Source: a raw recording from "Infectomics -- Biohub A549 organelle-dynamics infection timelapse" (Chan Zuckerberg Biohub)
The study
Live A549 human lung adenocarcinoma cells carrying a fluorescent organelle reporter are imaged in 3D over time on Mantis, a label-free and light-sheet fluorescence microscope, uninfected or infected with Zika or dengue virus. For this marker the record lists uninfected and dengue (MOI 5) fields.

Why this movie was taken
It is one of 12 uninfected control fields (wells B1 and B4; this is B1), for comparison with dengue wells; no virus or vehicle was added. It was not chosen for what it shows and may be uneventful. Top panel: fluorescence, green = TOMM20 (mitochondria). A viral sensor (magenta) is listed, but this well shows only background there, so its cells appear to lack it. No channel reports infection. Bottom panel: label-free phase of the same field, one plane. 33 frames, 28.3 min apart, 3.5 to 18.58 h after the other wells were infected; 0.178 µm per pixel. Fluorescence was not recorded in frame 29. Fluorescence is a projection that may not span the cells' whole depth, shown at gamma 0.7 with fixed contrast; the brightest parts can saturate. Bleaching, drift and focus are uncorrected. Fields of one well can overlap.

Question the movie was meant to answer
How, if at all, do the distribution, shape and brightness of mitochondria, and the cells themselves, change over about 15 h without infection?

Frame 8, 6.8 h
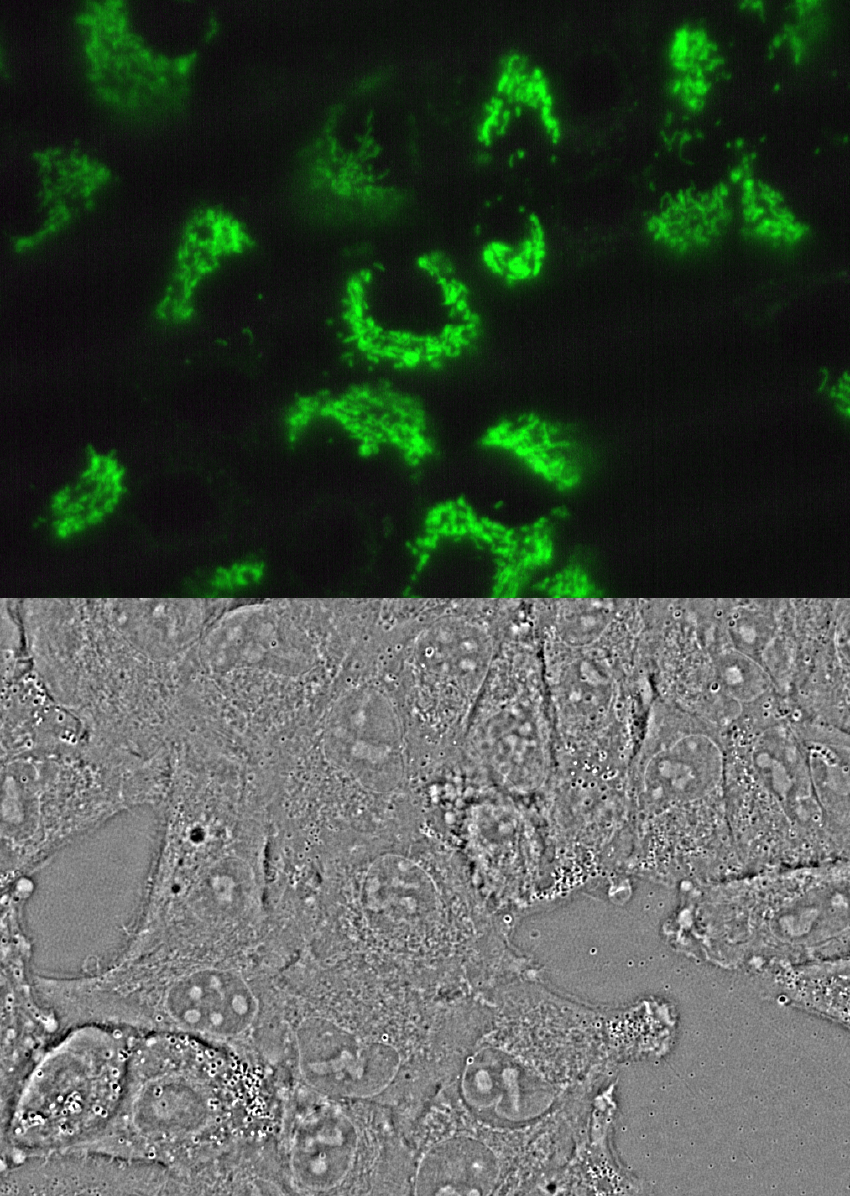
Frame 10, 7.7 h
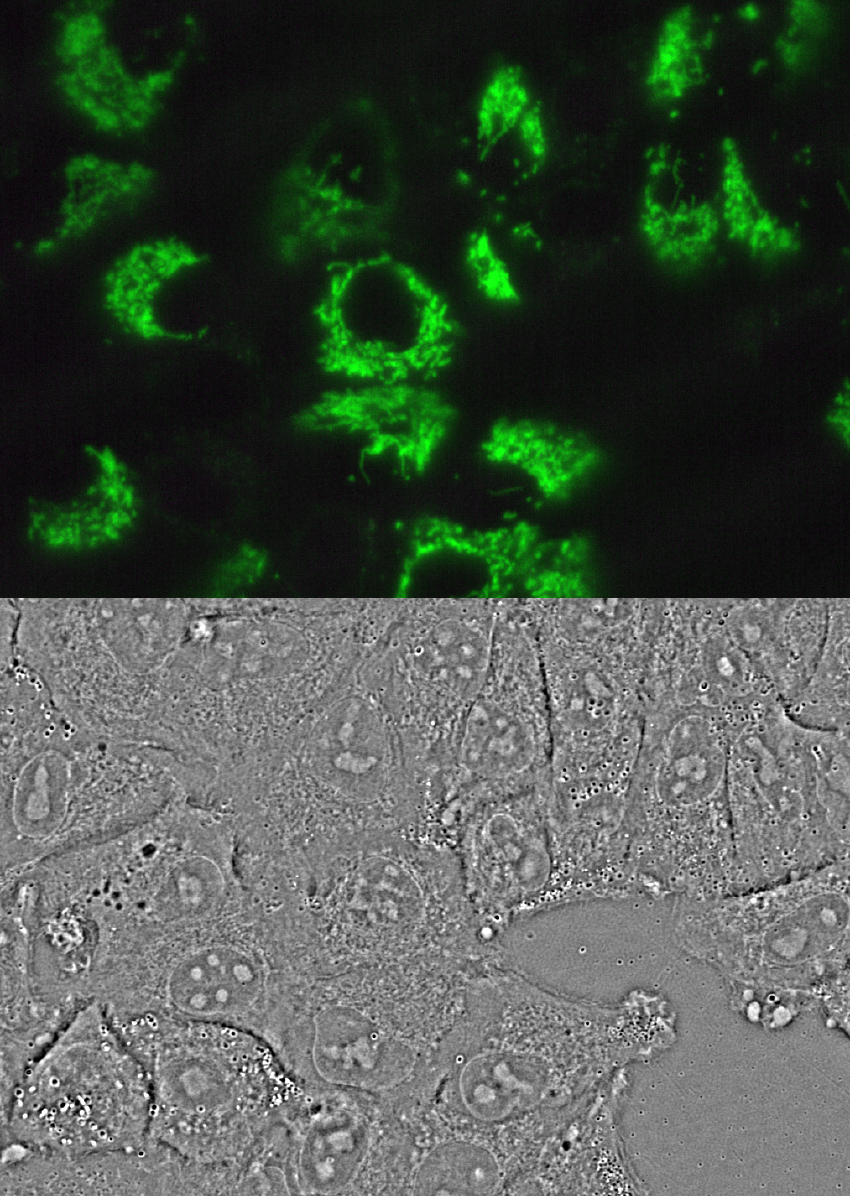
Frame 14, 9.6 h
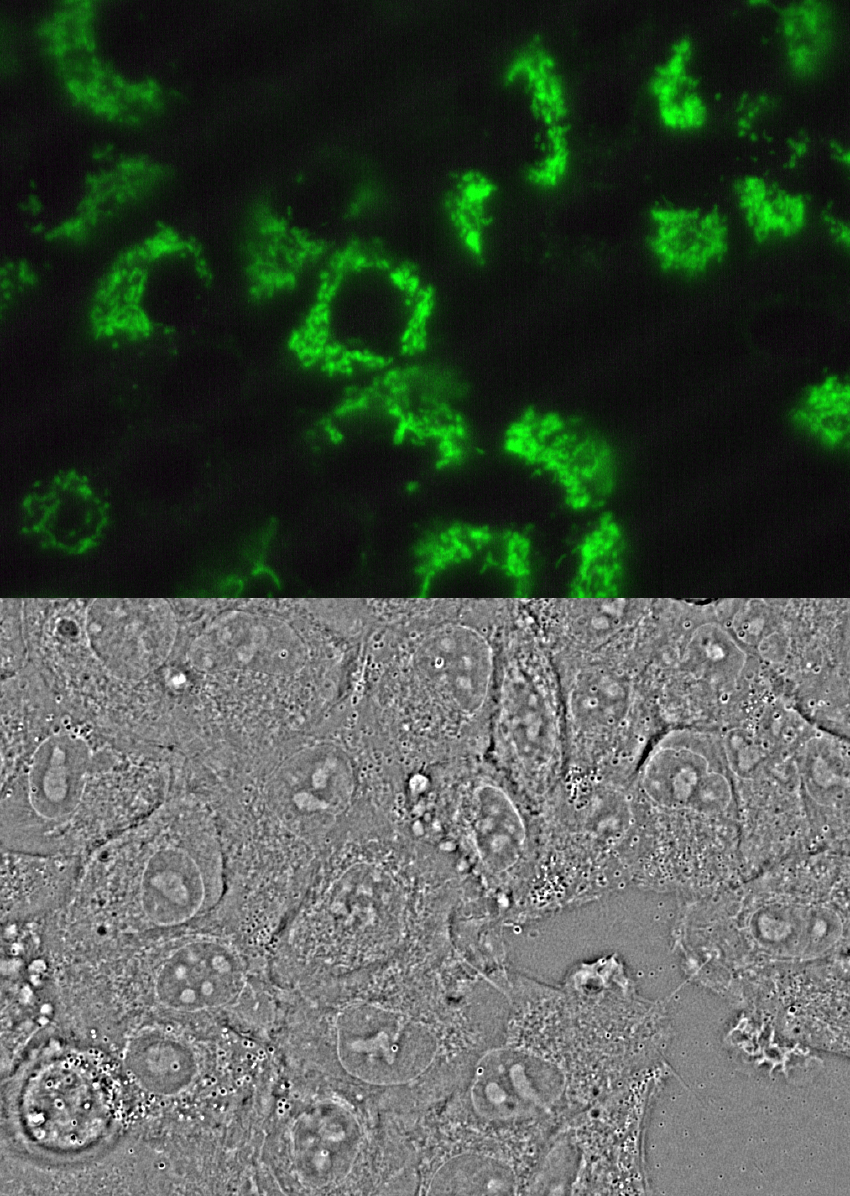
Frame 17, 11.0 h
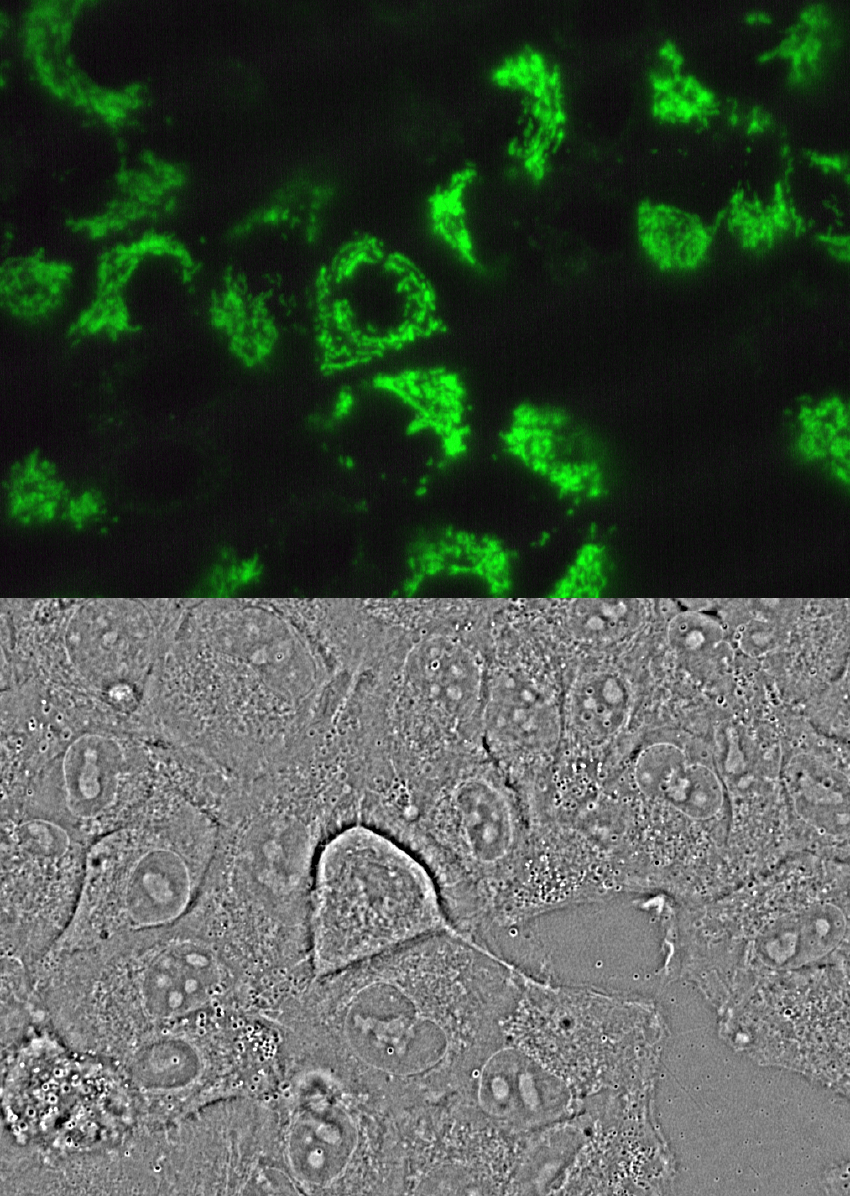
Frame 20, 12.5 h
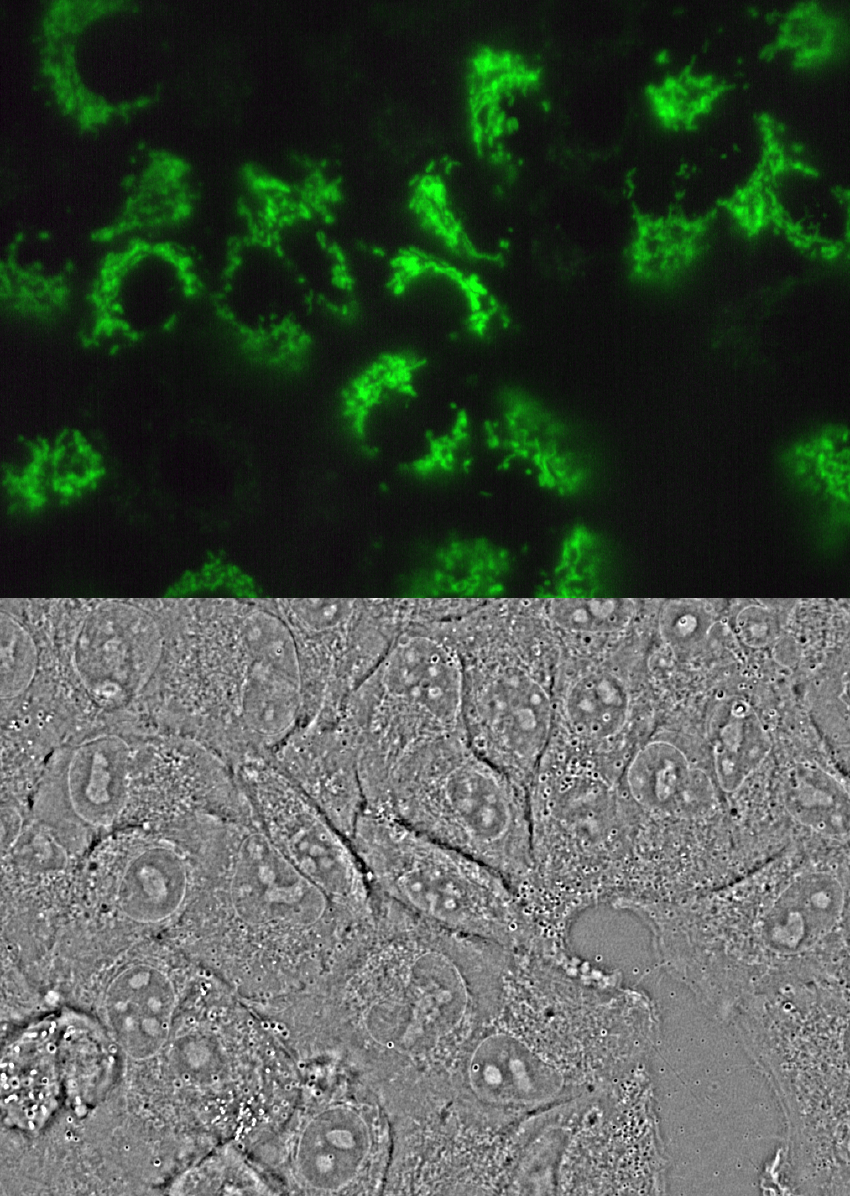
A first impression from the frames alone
Dark spheres follow ruffle collapse in two different edge cells. In the gap-edge cell, a larger dark sphere appears once its ruffle has collapsed (6.3 h), and several lie behind the next large ruffle (7.7 h). The notes miss an apparent repeat: a ruffled fold stands at the larger gap at 9.6 h, and by 10.1 h the lower edge cell contains one compact dark sphere that can be found until about 12 h. Contrast opposite to that of nucleoli fits fluid-filled macropinosomes. The same sequence in two cells makes ruffle-linked fluid uptake during gap closure more plausible, and a lifetime of one to two hours would suggest slow processing. Baseline uptake at free edges matters for a virus-entry experiment. Uptake itself was not seen.

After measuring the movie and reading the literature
Edge cells ruffle, then contain fluid-like bubbles
In lung cancer cells beside a closing gap, 6 of 12 newly seen dark bubbles about 2-3 µm wide came within about an hour of a membrane ruffle on the same cell, as ordinary gulping of fluid (macropinocytosis) would give, but 4 of 12 came with no ruffle seen and the fluid itself was never traced.

Limits first: no fluid tracer, inhibitor, z-stack or fast film is available, so uptake is untested. The statistical link between ruffles and spheres is weak.

Cells facing open space raise thin membrane sheets. A sheet that curls into a cup and seals traps medium in a large vesicle, a macropinosome, which moves inward and shrinks. The first reader proposed this for two edge cells in an uninfected field.

Both sightings are real. In the cell beside the left gap, a ruffle in frames 5-6 is followed at frame 7 by a new round dark sphere of 2.6 µm. In the lower edge cell, the frame-14 ruffle holds a cup-like profile, and in frame 15 a 2.0 µm sphere lies roughly 8 µm inward. The cup was not in the original note.

The sequence recurs in 3 of 5 other movies: another field of the same well, a second uninfected well and a dengue well. It was not found in a nearly confluent field or in a second dengue field. Scored by eye and not blind, 6 of 12 new spheres had a ruffle or cup on the same cell in the two preceding frames, 2 were unclear and 4 had none. A ring or cup directly preceded three.

Evidence against: the gap-edge cell held spheres from frame 1; one sphere grew behind a quiet edge; sphere A narrowed and then widened again, as movement through the single plane could cause. Large spheres lie near 10 of 100 ruffle detections one frame later and 4 of 97 one frame before. The paired test gives p=0.03, with one ruffle counted twice, and p=0.50 outside the main movie. Including smaller spheres gives p=0.19, and a place-matched test was null, though insensitive. Dark contrast alone does not prove fluid, because dust is also black-centred. The claimed 1-2 h lifetime is wrong for sphere B, followed for about 3.3 h.

Macropinocytosis remains the best explanation for the six ruffle-linked spheres (about 0.7, inferred), mainly because cups were caught in three ruffles. The chief rival is older vacuoles entering the plane beside edges that ruffle often. At 28 min per frame, short ruffles are missed, so neither ruffle-free spheres nor weak statistics exclude the process.

The record has no paper. The nearest known work filmed the same sequence by phase contrast in stimulated fibroblasts, with related light-sheet and shrinkage studies. What is left is the setting: unstimulated A549 cells at gap edges. This is probably ordinary cell behaviour; dextran with one-minute frames would settle it.

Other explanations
1. Pre-existing vacuoles or enlarged endosomes entering the single displayed plane, beside edges that ruffle often anyway: about 0.2 for the ruffle-linked six, and favoured for several of the others. For: 4 of 12 new spheres without a ruffle; spheres from frame 1; sphere A's rebound at frames 14-15; a weak spot already near sphere B in frame 14; weak statistics; the background frequency of ruffles in edge cells was not measured. Against: a cup or ring directly before three events; stable whole-field sharpness.
2. Droplets or debris out of focus: about 0.05. For: small dust in the empty gap is also black with a white ring, so dark does not prove low index. Against: dust cores are about 2 pixels with a tight ring; the spheres are uniformly dark to about 6 (A) and 4-5 (B) pixels with a softer rim.
3. Fusion or swelling of older vacuoles: about 0.05 for the six, but the better reading of B_2_001000 frames 20-22, where a sphere grows from 1.75 to 2.5 µm behind a quiet edge.
4. Slow processing as a special feature: cannot be judged; identity of single spheres over hours is uncertain.

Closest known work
Nearest: PMC4689489 (opened, passages). Phase-contrast films of PDGF-stimulated mouse fibroblasts show macropinosomes (0.2-5 µm) forming from peripheral ruffles and cups and moving toward the nucleus; most ruffles dissolve without one. Same: label-free ruffle-to-vesicle sequence, size, inward movement, many fruitless ruffles. Differs: stimulated fibroblasts, 10 s frames, 30 min. Left as new: only the setting, unstimulated A549 at gap edges over hours, without a tracer.
PMC8355319 (opened, passages): light-sheet films of macrophage ruffles sealing into fluid-filled macropinosomes.
PMC9203271 (opened, passages): macrophage macropinosomes shrink to about 20% of volume from 5 to 15 min, also resolution in EGF-treated HT-1080 cells; here narrowing takes hours, if it is the same process.
PMC13508796 (opened, passages): holographic tomography of early virus responses; macropinocytosis named only as an entry route in the passages seen.
PMC8236918, PMC8590015, PMC9630563: abstracts only.

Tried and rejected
LoG blob detection picked up boundary shadows and debris; shape filters still gave mostly false births: of 45 candidates in five movies and 9 in the sixth, about 12 were judged new spheres, so detector totals are not macropinosome counts. B_2_001000 frame 27 and B_2_002001 frames 7 and 15 were dropped because a sphere or vacuole was already there. The first ruffle detector flagged rounded and granular cells. The place-matched score was null and insensitive. Debris as focus monitor failed (box included cell texture). Refractive index was not testable. Data form: phase is one plane of a filtered, contrast-clipped display, so movement in depth could produce appearance, disappearance and apparent shrinkage, and clipping hides true depth; fluorescence projection plays no part. Reading excerpts alone would favour positives, hence the counts above.

